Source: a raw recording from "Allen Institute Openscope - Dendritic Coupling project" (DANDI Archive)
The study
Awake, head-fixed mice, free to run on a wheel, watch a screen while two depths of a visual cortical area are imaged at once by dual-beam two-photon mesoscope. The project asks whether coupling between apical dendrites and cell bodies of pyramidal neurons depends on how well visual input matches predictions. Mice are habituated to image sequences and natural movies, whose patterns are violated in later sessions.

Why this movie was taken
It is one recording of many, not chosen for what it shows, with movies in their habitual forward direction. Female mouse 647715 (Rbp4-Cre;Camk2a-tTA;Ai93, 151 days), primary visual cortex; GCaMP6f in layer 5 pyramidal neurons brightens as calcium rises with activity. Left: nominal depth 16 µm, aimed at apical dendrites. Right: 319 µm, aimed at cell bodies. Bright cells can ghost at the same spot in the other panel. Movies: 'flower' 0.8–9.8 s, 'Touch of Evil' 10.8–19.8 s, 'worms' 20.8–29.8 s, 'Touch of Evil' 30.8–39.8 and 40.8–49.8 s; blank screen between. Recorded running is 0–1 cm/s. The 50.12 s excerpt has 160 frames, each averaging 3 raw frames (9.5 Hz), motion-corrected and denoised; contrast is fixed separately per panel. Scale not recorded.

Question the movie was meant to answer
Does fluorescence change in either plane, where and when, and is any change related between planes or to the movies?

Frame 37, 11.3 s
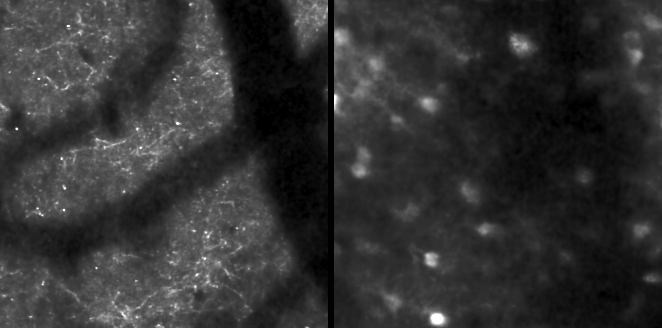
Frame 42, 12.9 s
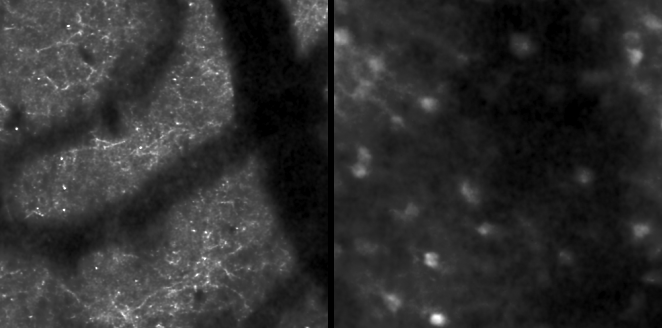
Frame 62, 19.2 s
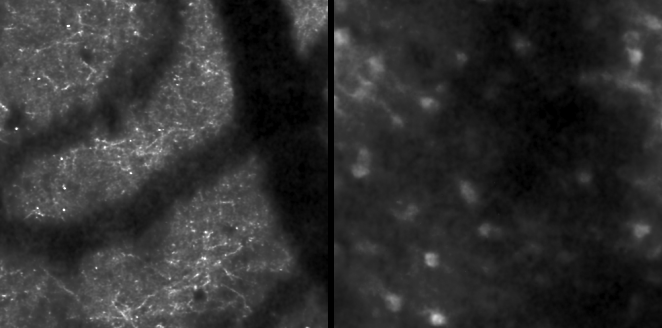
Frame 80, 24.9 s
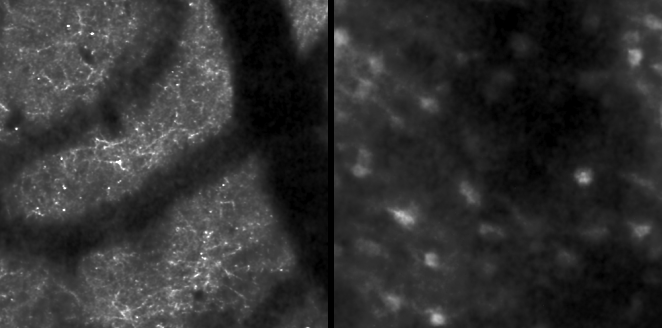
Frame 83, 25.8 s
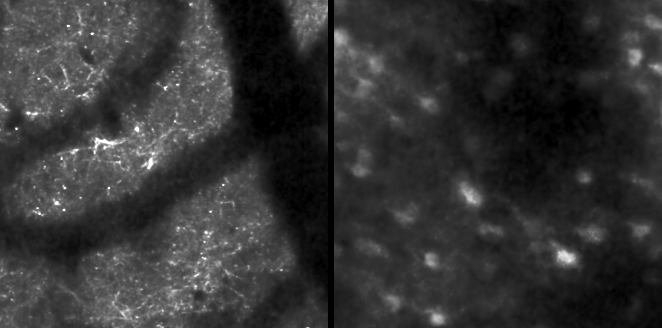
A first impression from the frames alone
A cell that fires twice after onset in two showings of 'Touch of Evil' is silent when the movie repeats immediately. Seen: this soma rises about 0.5–0.7 s and again about 3.2–3.4 s after the first and second onsets, and stays dim at both phases of the third. The second showing followed another movie ('worms'), while the third followed the same movie after a 1 s blank. Inference: rather than simply weakening movie locking, the loss could be stimulus-specific adaptation or reduced drive to a just-seen, predictable clip. The first-onset rise was about twice as large at the second showing's expense, in keeping with decline. One cell and three showings cannot exclude chance or a change of gaze.

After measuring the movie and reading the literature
Cell answers two film showings, skips the third
One deep cell in a mouse's visual cortex brightened at the same two moments in two showings of a film clip and stayed dim in an immediate third, but a single missed showing cannot tell suppression by repetition from ordinary unreliability, and two other cells responded more strongly in that third showing.

The cell is seen; the cause of its silence is not. The excerpt holds three of the session's showings of this clip, with one immediate repeat and no eye or pupil data, so the deciding test cannot be run.

The cell is a large pale soma in the deep plane. It brightened about half a second and 3.3 s after the first and second onsets of 'Touch of Evil', 7 to 27 times the noise, and stayed flat at both times in the third. It had no detected event in the other clips. Its two matched events would appear in some cell, under random timing, in 3.6% of cases, allowing for its choice from 52. Motion, focus, saturation, crosstalk and averaging could not make the main events or hide ones of that size, though a very small response could be missed.

It was not fading. Its first response halved from showing one to two and its second doubled, so silence does not complete a steady decline.

Did the repetition silence it? Two of the 51 other regions speak against a general rule: each fired at one movie time in the third showing and in one earlier showing, more strongly in the third. In another session of this mouse, three cells kept their timing when 'worms' was shown twice in a row, against at most one in shifted controls, although eight regions that had been active were not locked or not active again. This evidence is thin. Matches between the third and earlier showings are not clearly above chance (p=0.08), and the population correlation I first used disappears without those two cells.

Other measurements lean the other way. First-four-second events fell from 9 and 10 to 2, or 7, 8 and 2 without this cell (p=0.07), while later events did not fall. A shift of gaze, lower arousal or adaptation to early scenes could each do this. Two other clips had only four early events each, so the low count may be ordinary (p=0.51).

I commit to ordinary gain variability, about 50%, with shared state 22%, chance 14%, adaptation 12% and artefact 2%. Xia and colleagues (PMC8397750) describe movie episodes fixed in time and variable in size, which covers what was seen. PMC9481246 ties similarity between movie repeats to behavioural state. I found no paper on this dataset and none contrasting same with different preceding clips; that contrast is the only part left as new, and it is untested here.

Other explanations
1. Shared change of gaze or arousal early in showing 3, about 22%. FOR: first-4-s events 9, 10, 2 across regions; without the target 7, 8, 2 (6, 7, 2 cells), p=0.07 against showings 1+2. Early shallow-plane mean 0.30, 2.14, -0.47, a tiny change. 1 cm/s movement at 42.5-45 s covers the second phase only. AGAINST: 'flower' and 'worms' also had only 4 early events each (p=0.51), and summed activity ratio 3:2 is 0.52 with interval 0.01-2.11. Eye data not available. 2. Stimulus-specific adaptation or reduced drive to a just-seen clip, about 12%. FOR: the order fits; the same early drop; 140 d 'worms' fell from 14 events to 8. AGAINST: 2 cells larger in showing 3; 3 locked cells kept at 140 d; late events 3, 5, 7 in showings 1-3; the target's second peak grew. A version limited to early-movie cells is not excluded. 3. Chance alignment of unrelated events, about 14%. FOR: one post hoc cell; only 1 of 4 regions active in both showings 1 and 2 was locked (p=0.42 for one such cell). AGAINST: two matched events in that cell, 3.6% after selection. 4. Focus, motion, crosstalk, denoising, saturation, about 2%.

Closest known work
Nearest: PMC8397750 (opened, passages; Xia 2021). Mouse V1 cells answer a repeated natural movie in sparse episodes precise in time (about 0.6 s) and variable in gain; episodes in one cell vary separately across weeks; high trial-to-trial variability is stated. Same: fixed times, changing size, two episodes changing in opposite directions. Differs: many trials over weeks, no contrast of preceding clip. Left as new: only that untested contrast. PMC8397766 (opened, passages; Marks and Goard 2021): movie responses drift across sessions, also in layer 5, with substantial trial-to-trial variability; no immediate-repeat contrast. PMC9481246 (opened, passages): similarity between repeats of one natural movie depends on behavioural state; supports rival 1; Neuropixels. PMC10684504 (opened, passages): multi-day passive grating exposure selectively reduces the response to that grating; supports familiarity effects in general, at another timescale. PMC10506534 (search listing only): saccade-responsive visual cortex neurons. PMC10849505 (search listing only): sequence expectation in V1 layer 2/3.

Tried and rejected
Focus drift, motion, saturation, repeated frames, crosstalk: none explains the pattern. Finding the target in sister sessions: no convincing soma at the mapped place, though neighbouring cells align and a control cell is clear. rec_15983630: line noise gives 335 false regions. Summed activity as a suppression test: intervals too wide. Population correlation as evidence for retained locking: withdrawn, because it rests on two cells. rec_15983726 opened but not analysed: reversed clips and no immediate repeat of one forward clip. Peak-count thresholds and time windows were my choice; early counts held at three thresholds.

